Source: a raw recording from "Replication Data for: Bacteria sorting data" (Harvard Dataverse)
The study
The deposit holds the videos and images of group A Streptococcus taken inside a deterministic lateral displacement (DLD) device (device 1 in the paper) and in batch. A DLD device is a microfluidic pillar array that sorts particles by effective size; the collection concerns how shape affects the sorting of non-spherical objects. The species is non-motile, so movement is passive. Strain and whether the bacteria were alive are not recorded.

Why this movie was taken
To record passage along pillar rows, apparently in the section with the first critical diameter (inferred from the label). Flow runs left to right. The large fixed circles are pillars; small moving objects are bacteria or clusters (inferred). Top: transmitted light, probably brightfield, 40X by file name. Bottom: the same frames, smoothed, with static background and pillar vibration subtracted; mid-grey means no change, dark and bright are optical contrast, and faint pillar outlines are artefacts. There are no fluorescent markers and no recorded stimulus. The authors cropped the view to about two rows; all 63 frames of the clip are shown, enlarged 2x, from a JPEG-compressed source. Frame interval, duration, flow rate and scale are unknown.

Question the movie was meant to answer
What path do bacteria carried by the flow take relative to the pillar rows, and how are they oriented as they pass?

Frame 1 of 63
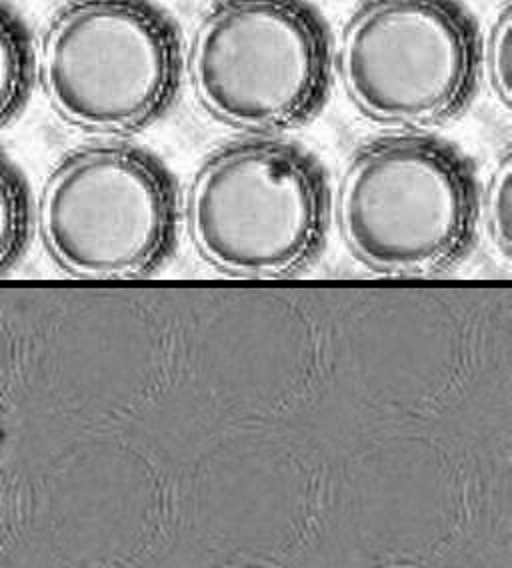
Group A Streptococcus is a non-motile, roughly spherical Gram-positive coccus. It divides mainly in successive parallel planes, and daughters that stay joined at their septa form pairs and chains, so one transported unit can be a single coccus, a diplococcus, a chain or a clump. Here the flow between pillars carries any such unit passively. In DLD arrays generally, each pillar row is offset slightly from the flow. Units whose effective radius keeps their centre within the first streamline band beside a pillar follow the fluid and eventually zigzag between rows, while larger ones are bumped along the row. For a chain, effective size depends on orientation: lying along the flow it presents roughly one cell width, but tumbling can present up to its length. The clip therefore tests which path the bacteria take and how shear and pillar contact orient them.

At the start, the lane between the two rows is essentially empty of moving cells. The only candidate is a small dark object at the upstream edge of that lane in the subtracted view, probably a bacterium or small cluster just entering, too cut off to judge its shape. The dark clump on the lower middle pillar vanishes on subtraction, so it is stationary and not part of the transported population.

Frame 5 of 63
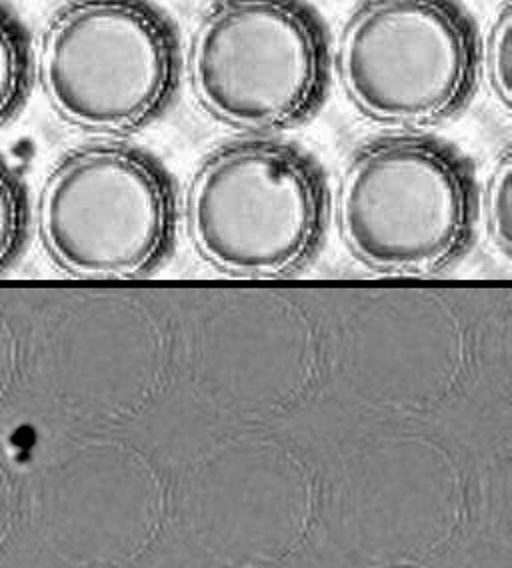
The flow has now carried one bacterial unit fully into the lane, confirming that the dark object at the upstream edge was a real moving particle. It is not a lone coccus: a large dark body has a smaller one on its side nearest the lower row, and the two keep their spacing as they advance. They are therefore probably joined, as a short chain or small clump held by undivided septa or surface adhesion, though individual cocci cannot be resolved and two close neighbours in the same flow are not excluded.

The unit lies across the flow in the open space between successive pillars, with its smaller end beside the lower pillar it is leaving. It moves forward with little sideways drift and, so far, little rotation. In this posture its length looks at least comparable to the narrow gap ahead, so pillar contact or shear would probably have to turn it. Whether it bumps or zigzags is still open.

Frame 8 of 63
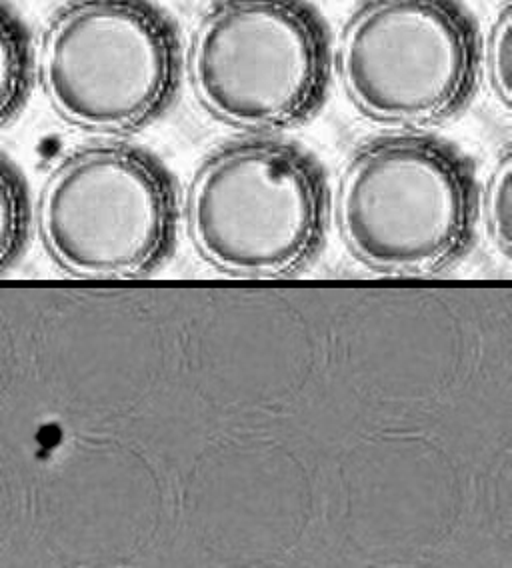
The unit has begun to turn as it nears the next gap, its larger end leading and its smaller end trailing beside the lower row. At the previous step it lay almost straight across the flow. Its axis now leans perhaps 20 degrees, and the tilt built up gradually as it moved forward. This is what shear would probably do: fluid near a pillar is slowed by the wall, so the end closer to mid-lane is carried faster. Acceleration into the narrowing gap could add to it by drawing an elongated body into line with the flow.

The two parts keep nearly the same separation while turning, which strengthens the case that they are physically joined. The smaller part looks fainter in transmitted light, perhaps because it is tipping out of focus. The larger part stays near mid-lane with almost no sideways drift and no clear pillar contact, so the rotation so far needs no collision. Bumping and zigzagging remain unresolved.

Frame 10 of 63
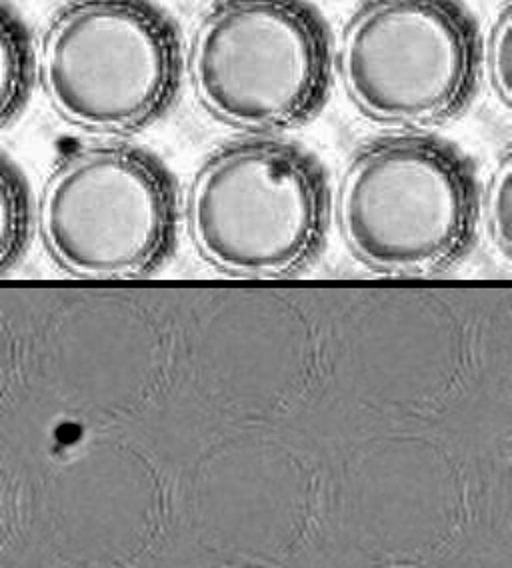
The unit keeps turning as the flow carries it to the mouth of the gap. Its larger end leads and its smaller end trails along the upstream shoulder of the lower pillar. The line joining the two has tilted from about 20 to about 30 degrees off the crosswise position, while their separation has changed little, so they still behave as one joined body. The larger part now looks slightly elongated along the flow, as if it too is a group of cocci turning with the whole, although individual cells remain unresolved.

The unit has shifted slightly away from the lower pillar, as fluid does when it bends around the pillar into the constriction. The smaller part now overlaps the pillar's optical rim, so light contact could be adding to the shear-driven turning. Forward motion quickens by about a quarter as the fluid begins to funnel into the gap, with no sign of snagging. This turn reduces the width the unit presents to the gap, but bumping cannot yet be told from simply following the flow.

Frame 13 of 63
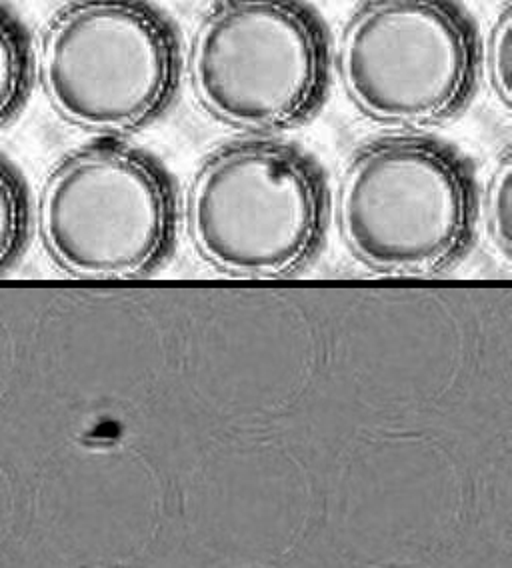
The unit is now passing the narrowest part of the gap, and it has swung most of the way into line with the flow. Its larger end leads and its smaller end trails close along the lower pillar's crest, with the axis tilted roughly 60 degrees or more from crosswise, up from about 30. Shear is probably strongest here, because the pillar walls are closest together, and the squeezing flow would also draw an elongated body into line. The two parts now merge into one wedge, although subtraction residue at the pillar rim makes the tail's exact shape and angle uncertain.

The unit speeds up markedly, moving about twice as far per frame as it did in the open space, as expected where fluid is forced through a constriction, so any touch against the pillar does not hold it. Turning has reduced the width it presents to the gap. It edges slightly further from the lower pillar's side, staying near mid-gap; whether wall contact or curving streamlines cause this remains open. Its path beyond the pillar will be more telling.

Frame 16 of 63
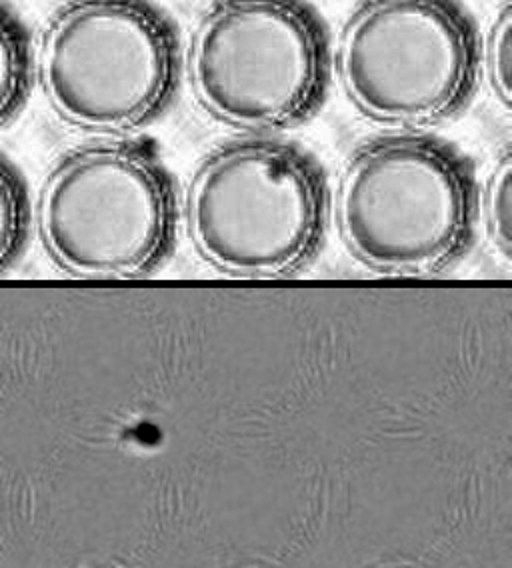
The bacterial unit has completed most of its quarter turn and leaves the gap nearly in line with the flow. Its larger end leads onto the downstream shoulder of the lower pillar, with the smaller end almost directly behind. A faint narrow tail has separated again from the earlier wedge, which supports two joined parts rather than a compact clump. This fits what is known of elongated particles in shear: they turn quickly while crosswise and linger when aligned, because little velocity difference then acts across their width.

The unit never stalls, though its last forward step is slightly shorter, as expected when fluid slows in the widening space. It dips only slightly toward the lower row, much less than the pillar surface falls away, so it is not hugging the pillar. It may be following spreading streamlines or have been displaced outward by the wall. Staying in the lane past this pillar argues against a zigzag crossing here so far, but does not prove bumping.

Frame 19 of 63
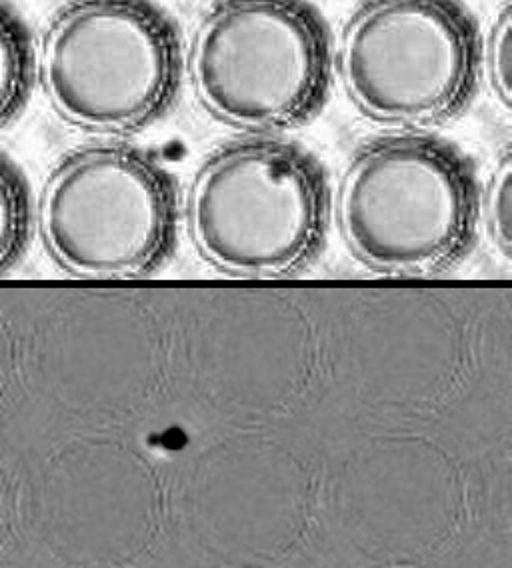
The bacterial unit has left the gap and travels lengthwise through the open space before the next lower pillar, its larger end still leading. Rotation has nearly stopped: the smaller end follows almost directly behind at nearly constant spacing, as expected once an elongated body is aligned and shear turns it only slowly. Clear of the pillar rim, the smaller part shows as a separate body with a faint, narrow junction to the larger one. This fits a short chain or an uneven clump, though individual cocci are still unresolved.

The unit slows progressively to about half its speed in the gap, as fluid does on spreading into the wider space; the slowing is smooth and keeps pace with the widening, so nothing suggests sticking to the pillar it left. It goes on dipping toward the lower row, more gently with each step, but has not turned into the opening between the lower pillars. It now lies low in the lane, below the crest of the next pillar, so staying in this lane will require it to be lifted, either by fluid diverging around that pillar or by contact with it.

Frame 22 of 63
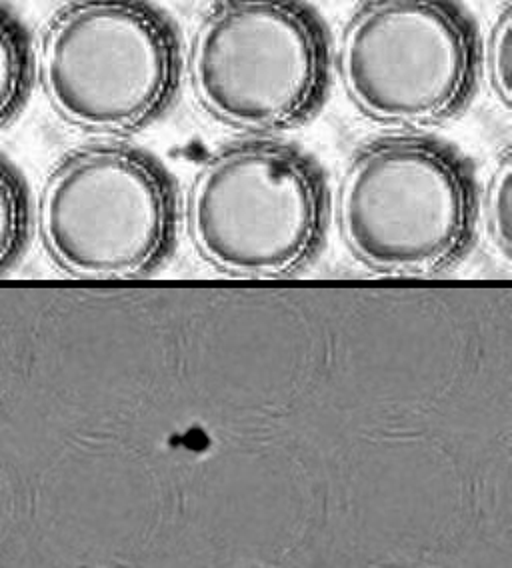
The flow has carried the bacterial unit lengthwise across the open space to the upstream shoulder of the next lower pillar, still with its larger end leading. Its axis stays almost parallel to the flow and the two parts keep nearly the same spacing, so this is a lingering alignment rather than a continuing tumble. Shear is probably weak out here, away from the walls, and acts across only the unit's narrow width.

The larger end now looks more angular, with a blunt point toward the upper row. That would fit several cocci packed together, perhaps rolling about the long axis, though a focus change could also alter its outline.

Forward steps remain fairly even and the unit has barely moved sideways. Its leading edge has come close to the pillar's optical rim, but without visible slowing or deflection, so contact is not established. The lift needed to clear the crest has yet to begin, leaving bumping and streamline-following unresolved.

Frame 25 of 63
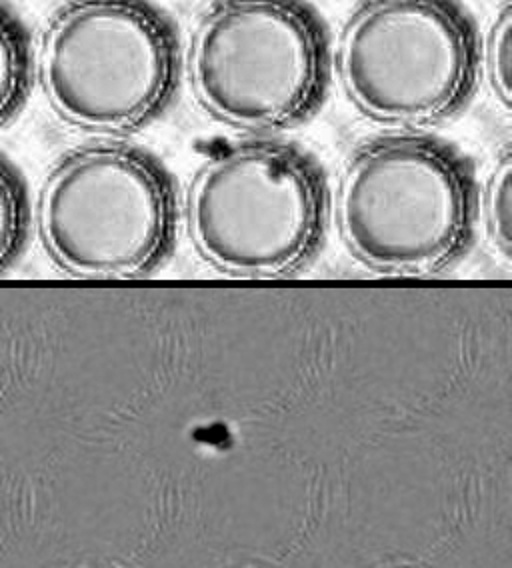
The bacterial unit has begun its lift over the second lower pillar: as its larger end reaches the upstream shoulder and overlaps the pillar's optical rim, the whole unit shifts toward mid-lane. The rise is gradual, and forward steps hold and then begin to lengthen, with no stall or abrupt kick. Fluid diverging around the pillar would move it this way, though gentle sliding contact could look similar, so the lift alone does not establish bumping.

The unit still travels almost lengthwise. Its smaller end now rides level with the larger one or slightly above it, a hint of further turning in the same sense as before, as expected if the pillar wall slows the leading lower side. That tilt is about 10 degrees and partly obscured by the rim. The trailing part also looks thicker and darker, and its narrow junction has filled in. Probably the cocci are rolling about the long axis or tipping into focus; growth or a change in attachment is unlikely over such a short passage.

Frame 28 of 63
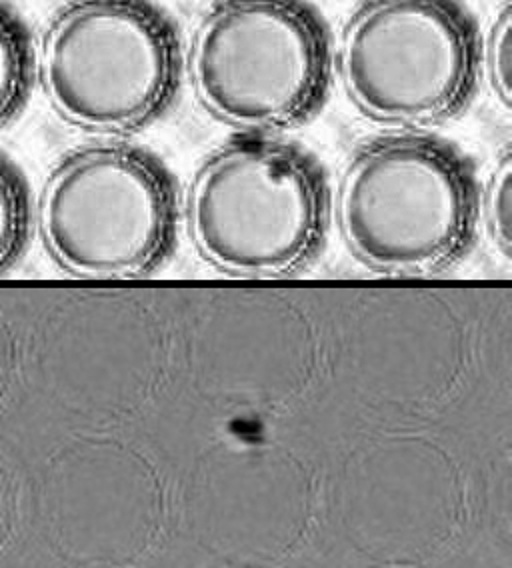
The bacterial unit has been lifted into the narrowest part of the second gap and is starting to tip past alignment. Its leading lower part stays beside the lower pillar's crest while the trailing part rides higher and catches up slightly, so the unit looks shorter along the flow. This continues the original sense of rotation and strengthens the earlier hint of turning. Fluid near the lower wall is slower, so shear would probably hold back the lower lead and carry the upper tail forward. Some shortening could also come from tipping out of the image plane, and rim residue makes the lower lobe and tilt angle uncertain.

Forward steps lengthen on the way into the constriction, as expected for a body carried by accelerating fluid. Brief contact with the crest remains possible, but nothing snags or kicks the unit sideways. It has now stayed above two successive lower pillars, which is compatible with bumping but also with the long stretches between zigzag crossings.

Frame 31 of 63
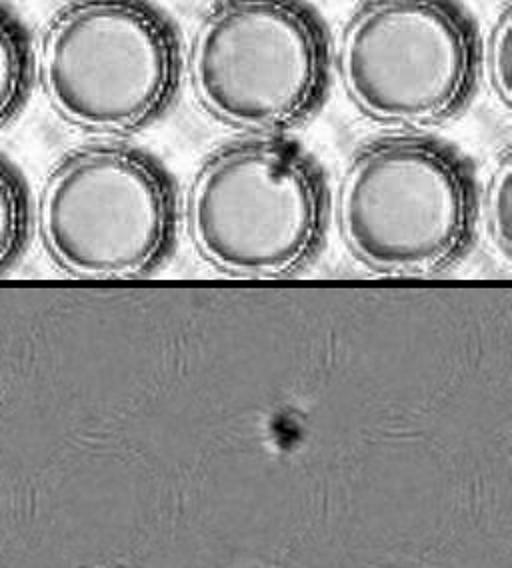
The bacterial unit turns quickly as it crosses the crest of the second lower pillar, swinging from just past alignment to nearly crosswise within about three frames. Its dark body shortens along the flow and deepens across it, with the lower part still slightly ahead. The axis moves on by some 40–60 degrees, the fastest turning so far, though the pillar rim blurs the outline. It continues the earlier sense of rotation, as expected if slow fluid beside the lower wall holds back the lower part while faster mid-gap fluid carries the upper part over. Rolling or tipping out of the image plane could also compact it, and residue beside the upper pillar obscures where its upper end lies.

In transmitted light the unit merges with the stationary clump on this pillar, but there is no evidence of capture: it crosses the constriction at about twice its open-space speed and slows by only about a fifth on leaving, as the fluid does. Overlap in the image need not mean contact. The unit barely dips as the pillar surface falls away, so it remains in the same lane, but bumping is still unproven.

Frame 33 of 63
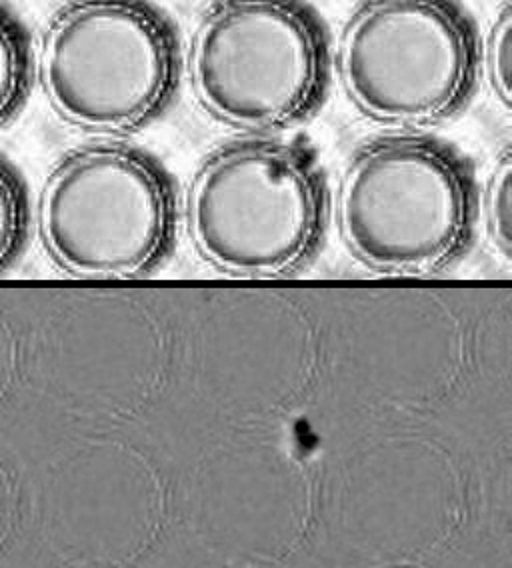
The bacterial unit has slipped free past the second lower pillar and is nearing the end of a half tumble. It stands nearly across the flow again, but with its ends apparently exchanged: the part that led through the gap now lies lower and only slightly ahead, and the former trailing part sits above it. The line joining them is now roughly 20 degrees off crosswise, completing the turn expected from slower fluid beside the lower pillar.

The compact body now resolves into two touching dark lobes with a fainter patch below. This fits a few joined cocci better than one large cell, although the closer lobe spacing suggests some tipping out of the image plane.

Transmitted light now separates the unit from the stationary clump, ruling out capture there. Its forward step shortens, as expected in widening flow, and it dips slightly toward the lower row while staying in its lane.

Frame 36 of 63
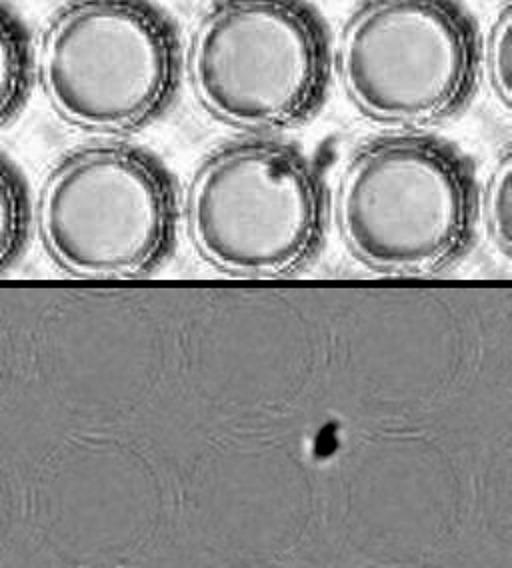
The bacterial unit has rolled through the crosswise position and completed its half tumble, so its former tail now leads. The upper end trailed slightly at first, drew level with the lower end one step later, then moved ahead, leaving the axis about 20 degrees past crosswise. The turn keeps its original sense, as expected if fluid near the lower row still lags that in mid-lane; shear acts most strongly on an elongated body when it lies across the streamlines.

The two lobes and the faint patch below them have merged into one longer, notched body, with the bulkier end low and a tapered end toward mid-lane. The cocci are probably rolling or tipping back toward the image plane.

The unit has cleared the second pillar, advancing steadily with a slight dip. Its lower end reaches into the mouth of the opening between the lower pillars, where a zigzag crossing could occur, but so far it is carried forward rather than down.

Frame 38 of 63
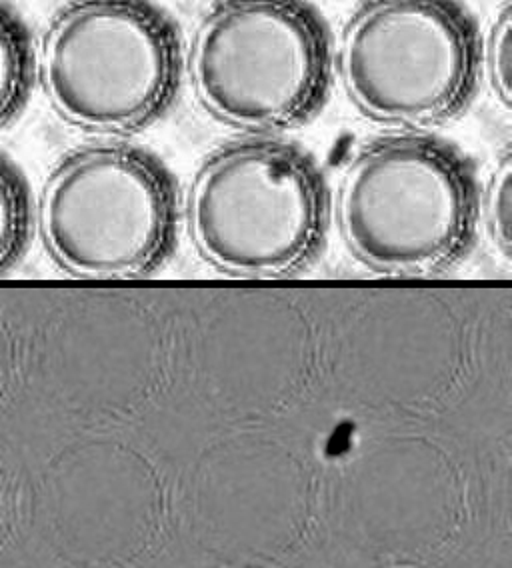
The bacterial unit is crossing the open space toward the third lower pillar as a single, nearly straight rod, turning only about 5 degrees per frame. Clear of the pillar rims, it shows in transmitted light as an evenly dark body about twice as long as wide. This favours a short chain of cocci lying near the focal plane over an irregular clump, although no septa are resolved and a slightly bulkier lower end persists after subtraction.

The upper end still leads, with the axis now nearly 30 degrees past crosswise, up from about 20. It approaches the gap in much the same posture as it approached the first one, but with its ends exchanged: about half a tumble over two pillars.

Its earlier dip has levelled off while forward steps stay even. The lower end is past the middle of the opening between the lower pillars without having been drawn in, making a zigzag crossing here unlikely. No contact has lifted it yet, so bumping remains unproven.

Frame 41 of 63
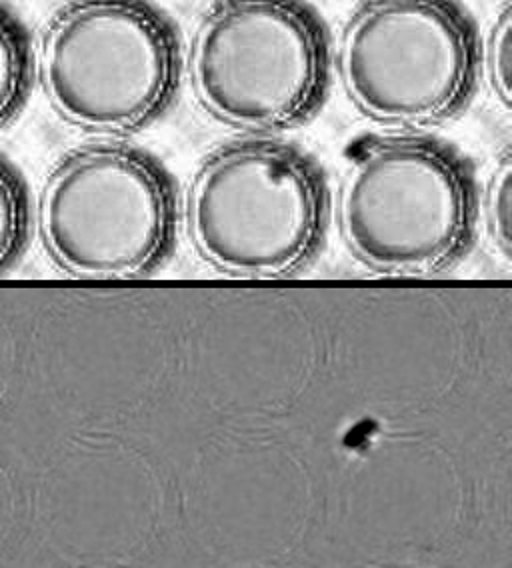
The bacterial unit is rising toward the upstream shoulder of the third lower pillar and keeps turning toward alignment, now with its tapered former tail leading. Its axis moves from nearly 30 to about 45 degrees off crosswise in the same sense as before, still at the slow pace of the open space, so the stronger turning expected near the wall has not yet set in. Probably the fluid near the pillar lags around the low, bulky end while the leading end enters slightly faster flow.

The centre shifts toward mid-lane while forward steps stay roughly even. This lift begins before any clear wall contact, so diverging fluid could account for much of it; the low side now overlaps the pillar's rim, and light sliding contact is possible.

The zigzag opening is now behind it, so the unit is set to pass above a third successive lower pillar. This favours row-following, but still does not establish bumping. A small bulge below the trailing end may be another coccus or rim residue.

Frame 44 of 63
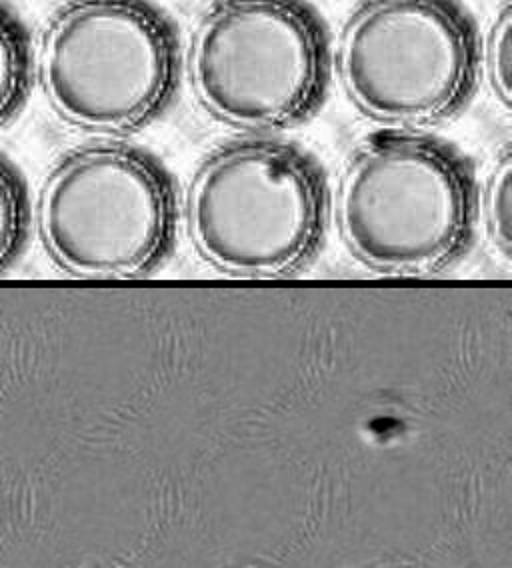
The bacterial unit is entering the third gap and has swung almost into line with the flow, with its former tail leading. Its axis turns from about 45 to roughly 80–90 degrees off crosswise in three frames, several times faster than in the open space, repeating at this pillar the alignment seen at the first, but with ends exchanged. Strong shear beside the lower pillar and stretching flow in the narrowing gap probably drive this together, so the unit presents a smaller width to the constriction.

Forward steps lengthen by about half as the unit rises toward the crest, which argues against snagging. The body overlaps the pillar's rim, so sliding contact remains possible, but there is no abrupt sideways kick and streamline-following could also produce the lift.

The small lower bulge travels with the unit and now lies nearer its middle, making fixed rim residue an unlikely sole cause. It may be an attached coccus, although the cell's optical overlap with the rim could create a similar moving shadow.

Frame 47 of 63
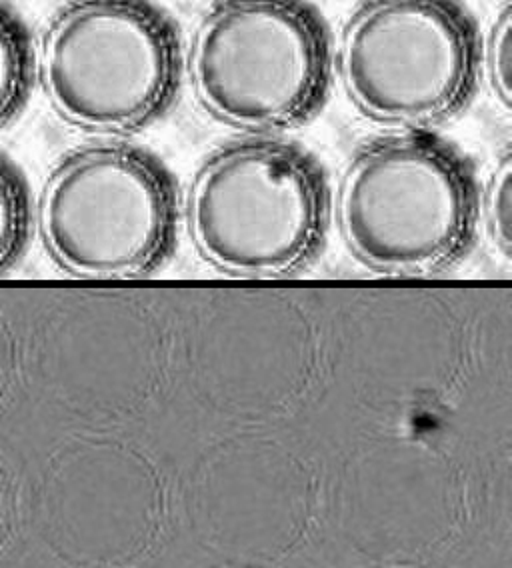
The bacterial unit is carried over the crest of the third lower pillar and onto its downstream shoulder, staying in the same lane. Its lift ends near the crest and a slight dip begins. Through the narrowest part it moves about twice as far per frame as in the open space, the same peak speed as in the two earlier gaps, so nothing holds it against the wall.

The aligned posture is brief this time. The unit enters lengthwise, then shortens progressively into a compact wedge, whereas after the first pillar it stayed elongated across the whole open space. It is probably tipping past alignment, as at the second pillar, with slow fluid by the lower wall holding back its lower side. Tilt out of the image plane or rolling could also shorten it, and the pillar rims hide any faint upper or lower parts, so neither the angle nor the lower bulge can be settled.

Three successive passages above lower pillars strengthen row-following, but without a visible sideways kick they still do not distinguish bumping from a long stretch between zigzags.

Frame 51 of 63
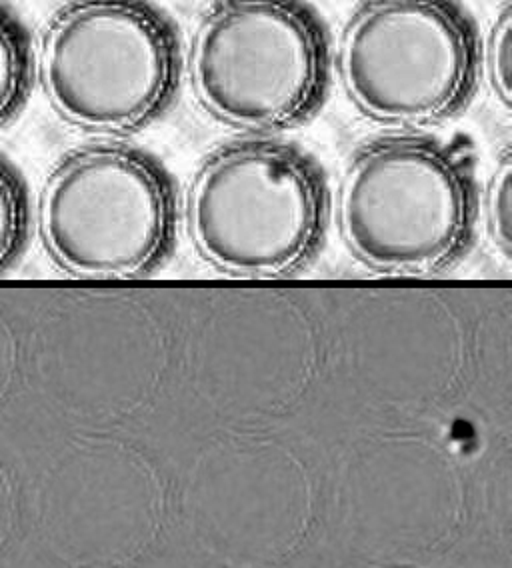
The bacterial unit leaves the third lower pillar and is close to completing a full turn. It now stands almost crosswise, with its large part toward mid-lane and a smaller part beside the lower row, only slightly ahead. The smaller part emerges gradually below the larger one, leaving the axis perhaps 20–25 degrees short of crosswise. If the turning sense never reversed, this restores nearly the posture seen at entry after about three pillars. It also supports the tipping suspected at the crest: slow fluid near the wall probably held back the lower end while the large end was carried over it.

The return of this unequal pair favours a lasting uneven chain or clump. The bright patch beside the small part may be defocus, so cell number remains unresolved. The faint upper material fades as the unit clears the upper pillar and was probably rim residue.

Forward steps shorten in the widening flow and the unit dips gently, without sticking. The next zigzag opening lies ahead, so its path there is still undecided.

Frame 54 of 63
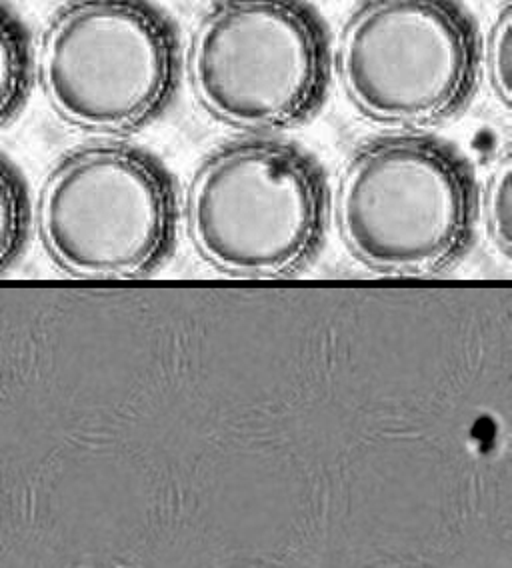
The bacterial unit has reached nearly the crosswise posture and is within about 10 degrees of completing a full turn. Wherever its axis can be read it has advanced in the same sense since entry; only over the third crest does the pillar rim hide it. Its large end lies toward mid-lane and its small end almost directly below, much as when it entered about one full pillar cycle after another, three pillars ago. The last stretch of rotation is small and gradual, as expected now that the unit has left the strong shear beside the third pillar.

A narrow dark bridge becomes clearer between the two parts before the small one fades, strengthening the case that they are joined. The small part fades most in transmitted light and sits slightly closer to the large one, so it is probably tipping out of the image plane rather than detaching.

Forward steps shorten to their open-space value and the dip levels off. The unit settles about a sixth of its length closer to the upper side of the view than in the two earlier open spaces, where it had returned to nearly one level. Because the rows themselves rise slightly along the clip, this is a shift along with the lower row. It is the best hint so far of a push from a pillar, but no contact is seen and the exact flow direction is not recorded. The unit crosses the mouth of the opening between the lower pillars without being drawn in.

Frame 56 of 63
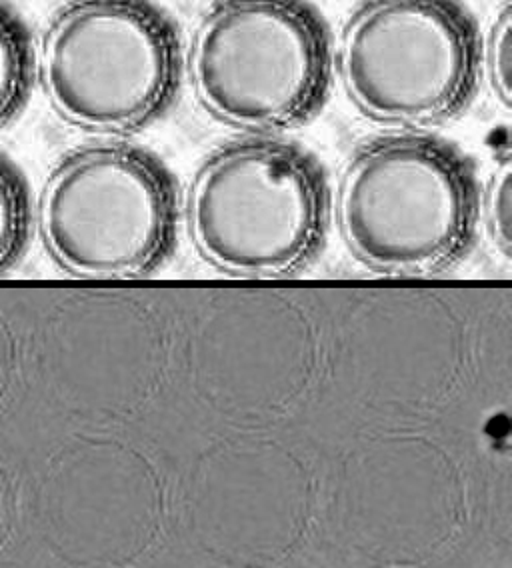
The bacterial unit is beginning its lift toward a fourth lower pillar, still lying almost crosswise with its large end toward mid-lane. The rise is small but progressive, starting as the earlier dip ends and while forward steps stay even. Fluid dividing around the pillar ahead probably accounts for it, because the large end is still clear of that pillar. The small end is close to its rim, so light contact there cannot be excluded.

The axis barely turns over this stretch, as expected in the weaker shear between pillars. The faint small part stays just below the large one and moves with it, which supports tipping or defocus rather than detachment.

The unit has now passed most of the opening between the lower pillars and is moving away from it, making a zigzag crossing here unlikely. Row-following gains support, but its leading side is reaching the edge of the view, so this pillar may not reveal whether it is bumped.

